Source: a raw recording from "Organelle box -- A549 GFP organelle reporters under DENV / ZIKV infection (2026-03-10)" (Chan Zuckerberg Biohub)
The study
Live human lung adenocarcinoma A549 cells, each well carrying one GFP-tagged organelle marker, were imaged in 3D every 6 h on a spinning-disk confocal in two uninfected wells, a Dengue-infected well and a Zika-infected well. The collection allows organelles and cell shape to be compared across these conditions.

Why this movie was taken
It is one uninfected control field, from well A2, among 31 control fields (wells A2, B2) and 16 fields per virus with this marker. It was not chosen for what it shows. Left panel: GFP-H2BC21, a histone marking chromatin, as the archive's maximum projection, which may not span the cells' whole depth; it is reduced in size and shown at gamma 0.7 with fixed contrast, and the brightest parts can saturate. Right panel: label-free phase of the same field, one plane, reconstructed from brightfield. Scale 0.353 µm per pixel. Only 4 frames, at 0, 6, 12 and 18 h after the first; cells can move, divide or detach unseen between them. No correction for bleaching, drift or focus was added. No virus was added to this well. Fields of one well may overlap and are not independent replicates.

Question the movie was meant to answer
Without virus, what do the nuclei, chromatin and cells look like over 18 h, and what, if anything, changes, as a baseline for the infected wells?

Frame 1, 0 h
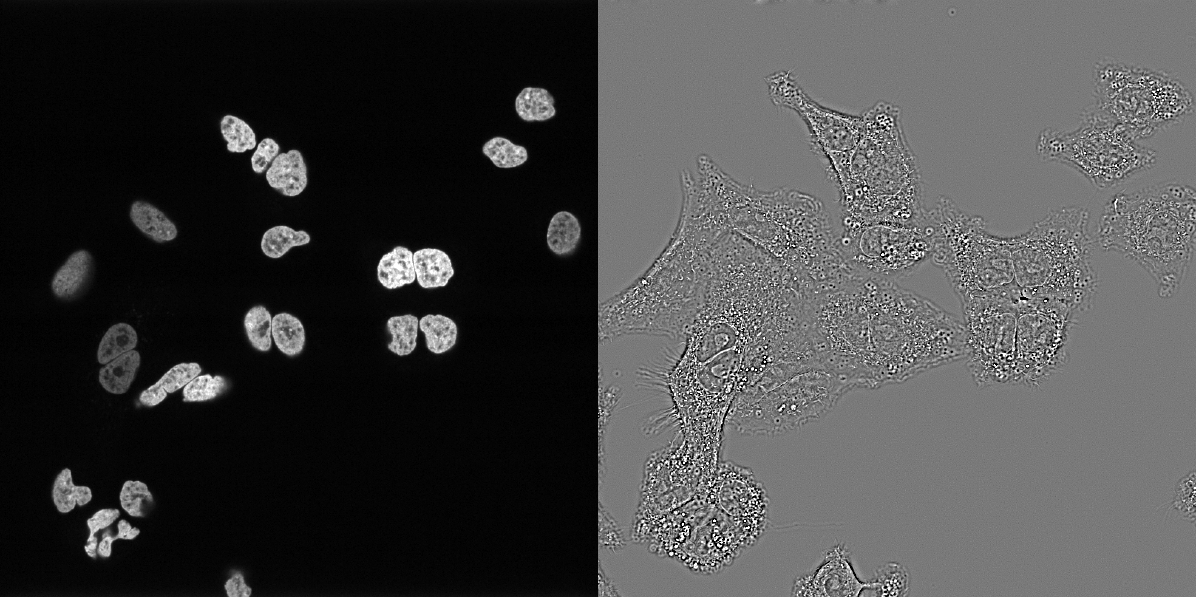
A549 cells are an epithelial line from a lung adenocarcinoma, growing here as spread, adherent islands with open substrate around them. GFP-H2BC21 is a core histone built into nucleosomes, so its signal maps where DNA is packed: denser chromatin shines brighter, while nucleoli, where ribosomes are assembled, exclude it and appear as dark holes. In a dividing cell, the same marker would show compact chromosomes. With no virus added, this well asks how much nuclear shape, chromatin texture and cell number vary on their own, a baseline for Dengue and Zika, which replicate in the cytoplasm.

At the start, the roughly two dozen nuclei all look like interphase, with mottled chromatin, nucleolar holes and no mitotic figure. Several sit in tightly pressed pairs of matching brightness, either binucleate cells or daughters of a recent division; one frame cannot separate these. Nuclear shape is already irregular without infection: one nucleus carries a bud-like lobe, and the lower-left cluster includes a deeply lobed or fragmented one, probably reflecting the unstable genome and past division errors common in cancer lines. Brightness differs between cells, more likely from unequal tagged-histone expression than from DNA content alone. In phase, cells are flat and granular, with fine fibres at one edge suggesting recent retraction.

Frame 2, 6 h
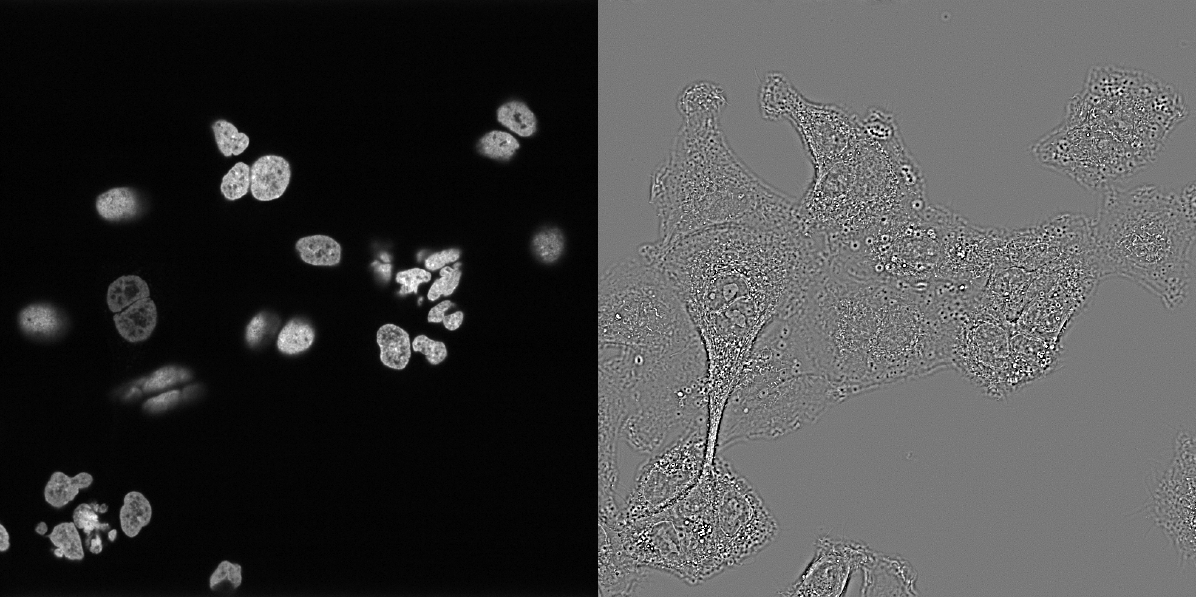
The main change is in the right-hand cluster, where cells have divided unseen. Of its four nuclei, the two brightest have given way to four lobed chromatin masses, and one of the two below to a cleft nucleus and a small lobed one, each with about half the parent's H2BC21 signal; the fourth is still whole. Within one lineage this histone signal roughly follows DNA amount, so even halving points to ordinary bipolar mitosis, with lobed nuclei re-forming around the daughter chromosome sets. Multipolar division or interphase fragmentation is less likely, although blur hides part of the uppermost signal. A tiny separate fragment is probably a micronucleus, from a minor segregation error. Apoptosis fits poorly, since chromatin stays mottled and cells stay spread. In the lower-left cluster, the fragmented chromatin now appears as one budded nucleus and one still in pieces, in attached cells.

The dim pair moved together by nearly 20 µm and lies within one cell body, favouring a binucleate cell. That cell now has a long trailing tail, and its retraction fibres are gone. The budded nucleus is probably the one now smooth and oval, reshaped as its compact cell spread. At upper right, two cells that barely touched have pressed together, so close nuclei need not be sisters. Blurred nuclei probably lie outside the projected depth, so their lost texture is not chromatin change.

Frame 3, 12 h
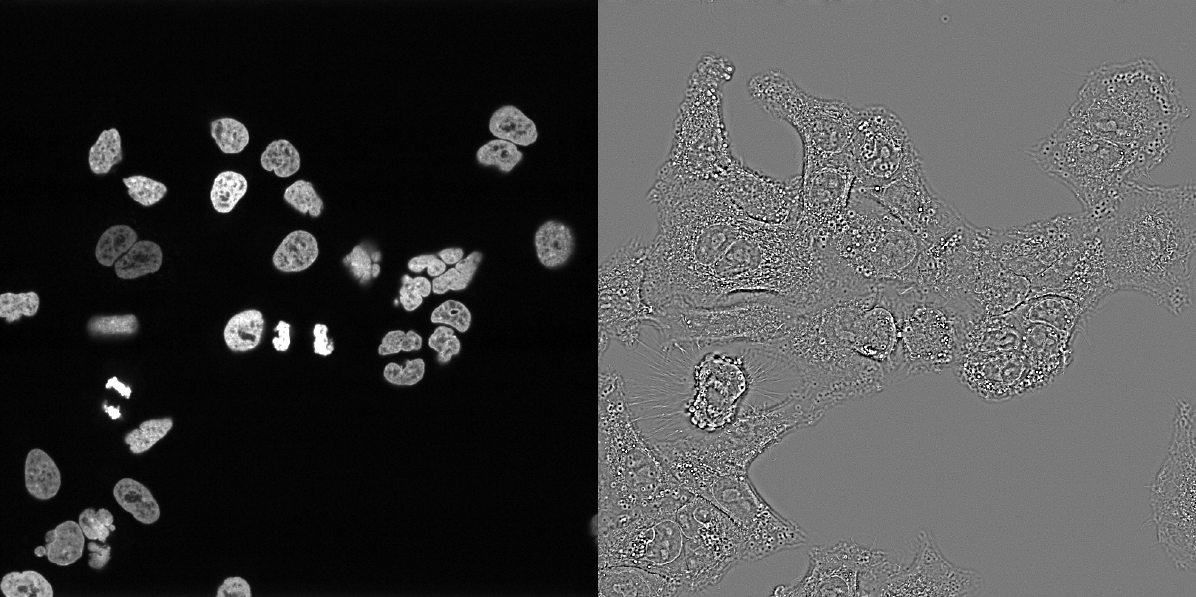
The population is proliferating, and two cells are caught separating their chromosomes, with H2BC21 compacted into paired, very bright masses without nucleolar holes (brightness here may saturate). Below the binucleate cell, an anaphase cell has rounded up while retraction fibres keep it anchored. In the central cell, the sets are farther apart, about 14 µm against 9 µm, and phase shows a cleft between them, so cytokinesis is under way. It probably came from one of the close pair there at 6 h; the neighbouring nucleus remains in interphase, suggesting separate cells. Both divisions look bipolar, though unequal masses in the rounded cell could reflect tilt or missegregation. Near the top, one large nucleus has been replaced by two with about half its signal each, probably an unseen division.

In the right-hand cluster, the last undivided nucleus has also given way to two equal ones. The original four nuclei are now about eight, total chromatin signal is little changed, and phase shows outlines between the lower ones. This supports successive bipolar divisions, after which daughter nuclei stay lobed for hours; it argues against fragmentation or apoptosis. Truly fragmented chromatin, with small satellite bodies, remains in the lower-left cluster. The dim pair moved about 20 µm together and its cell pulled in the tail without dividing, strengthening the binucleate reading.

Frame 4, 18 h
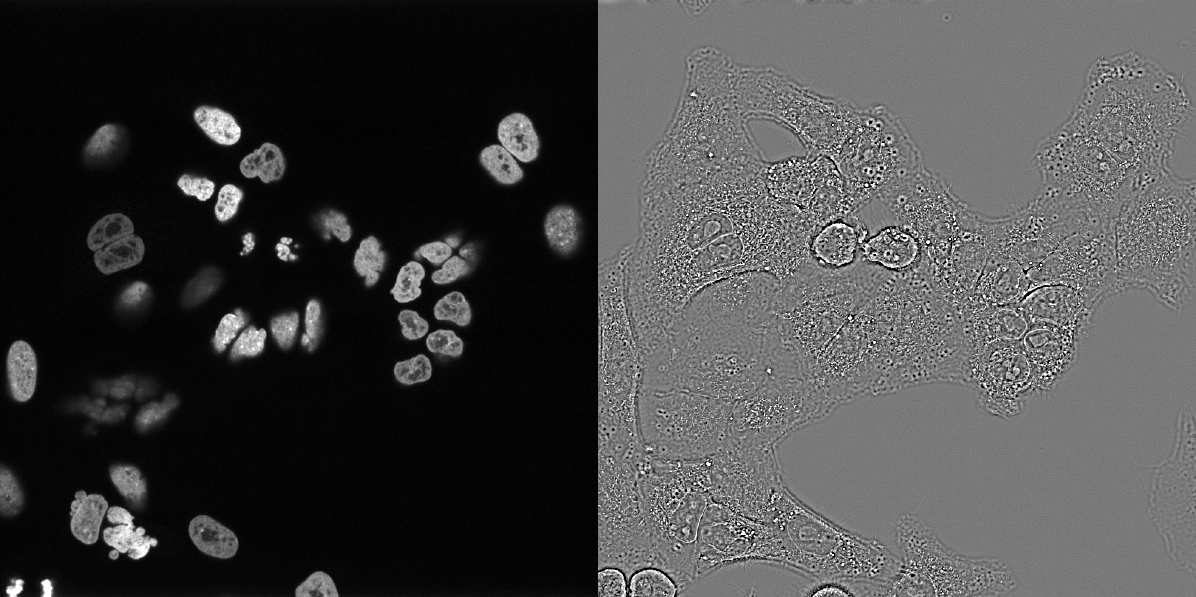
The cells keep dividing, and those caught in mitosis at 12 h have re-entered interphase. In the central group, the two chromosome sets have decondensed; four mottled nuclei now stand where there was one interphase nucleus plus those sets, so the neighbour probably divided unseen. The rounded cell below the binucleate one has respread, and two lobed, blurred nuclei lie side by side at its site, most simply its two daughters. Their lobes are no proof of missegregation, since other fresh daughter nuclei here are lobed too. Beside the closing upper-left bay, the brightest interphase nucleus of 12 h has been replaced by two compact ones with about half its signal each, probably another unseen division.

Two newly rounded daughters, still joined by a narrow bridge, lie above the central group, probably from the large nucleus now missing there. Their small, clumped chromatin with stray pieces suggests telophase; lagging chromosomes are possible, but only about half the parent's signal is in view, so part may lie outside the projected depth, and death is not excluded. Another rounded pair with compact chromatin sits at the lower-left edge.

The dim pair, which moved only about 6 µm, still has not divided. In the right-hand cluster, the lower four nuclei have become rounder, each within its own outline. The lower-left fragmented chromatin persists in attached cells, and neighbouring cells at the upper left have bridged their open bay. Active division, lobed daughter nuclei and micronucleus-like buds are therefore part of this field's virus-free baseline.

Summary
A549 cells move, divide and build new contacts on open substrate, while H2BC21 follows their chromatin through the cycle: mottled in interphase, compact in mitosis. At 0 h roughly two dozen nuclei were visible, all apparently interphase, and several were already lobed or fragmented. By 6 h three of the four nuclei in the right-hand cluster had probably divided unseen, and by 12 h the fourth had too, giving about eight nuclei from four with little change in total chromatin signal. At 12 h two cells were separating chromosomes, one of them rounded up and held by retraction fibres. By 18 h both had returned to interphase, the rounded one leaving two lobed, blurred nuclei, and two more rounded pairs carried compact chromatin. The dim nuclear pair travelled together throughout without visible division. Nuclear number rose to nearly forty, though fragments, edge crossing and defocus make this approximate. The cells also spread and partly closed the gap between the upper-left neighbours.

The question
The movie answers this partly. Without virus, most nuclei stay smooth to mildly irregular, with mottled chromatin and nucleolar holes in all four frames. The main change is proliferation: bipolar divisions caught at 12 h, others inferred in every interval from nuclei replaced by two with half the signal, lobed daughter nuclei, and re-entry into interphase. Cells also migrate and spread. Lobed or fragmented nuclei, bright condensed chromatin and rounded cells therefore cannot by themselves be read as viral effects. In another uninfected well, a bipolar telophase likewise left lobed nuclei 6 h later. The 6 h gaps hide most mitoses, so origins are inferred, and the compact clumps at 18 h could still include dying cells. Blurred nuclei and fixed contrast limit texture and brightness comparisons. One field cannot give baseline rates; the other control fields are needed.

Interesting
1. The right-hand cluster's lobed nuclei look fragmented at 6 h, but halved signals and later cell outlines fit four bipolar divisions, and the lower nuclei round up by 18 h. By contrast, the lower-left fragmented chromatin persists for 18 h in attached cells, perhaps because they tolerate segregation errors. The divisions are fairly certain; the cause of the lower-left fragments is not. Imaging every 5 min, with lamin, p53/p21 and cleaved-caspase-3 staining afterwards, would separate post-mitotic lobing, mitotic error and death.

2. The dim pair stays together for 18 h, travels about 45 µm, nearly all of it in the first 12 h, and turns within what looks like one cell. It is probably binucleate and may be arrested, but 18 h may be shorter than one cycle. A membrane label, a FUCCI reporter and longer tracking would test this.

3. The two upper-right cells, barely touching at 0 h, have closely apposed nuclei from 6 h on, and fine lines run between the nuclei in phase at 12 and 18 h. Tight adhesion is therefore likelier than fusion, though a line in phase is not proof of two membranes. Mixing cells with two cytoplasmic colours and a membrane dye would show whether contents mix, which matters if fusion is scored in infected wells.

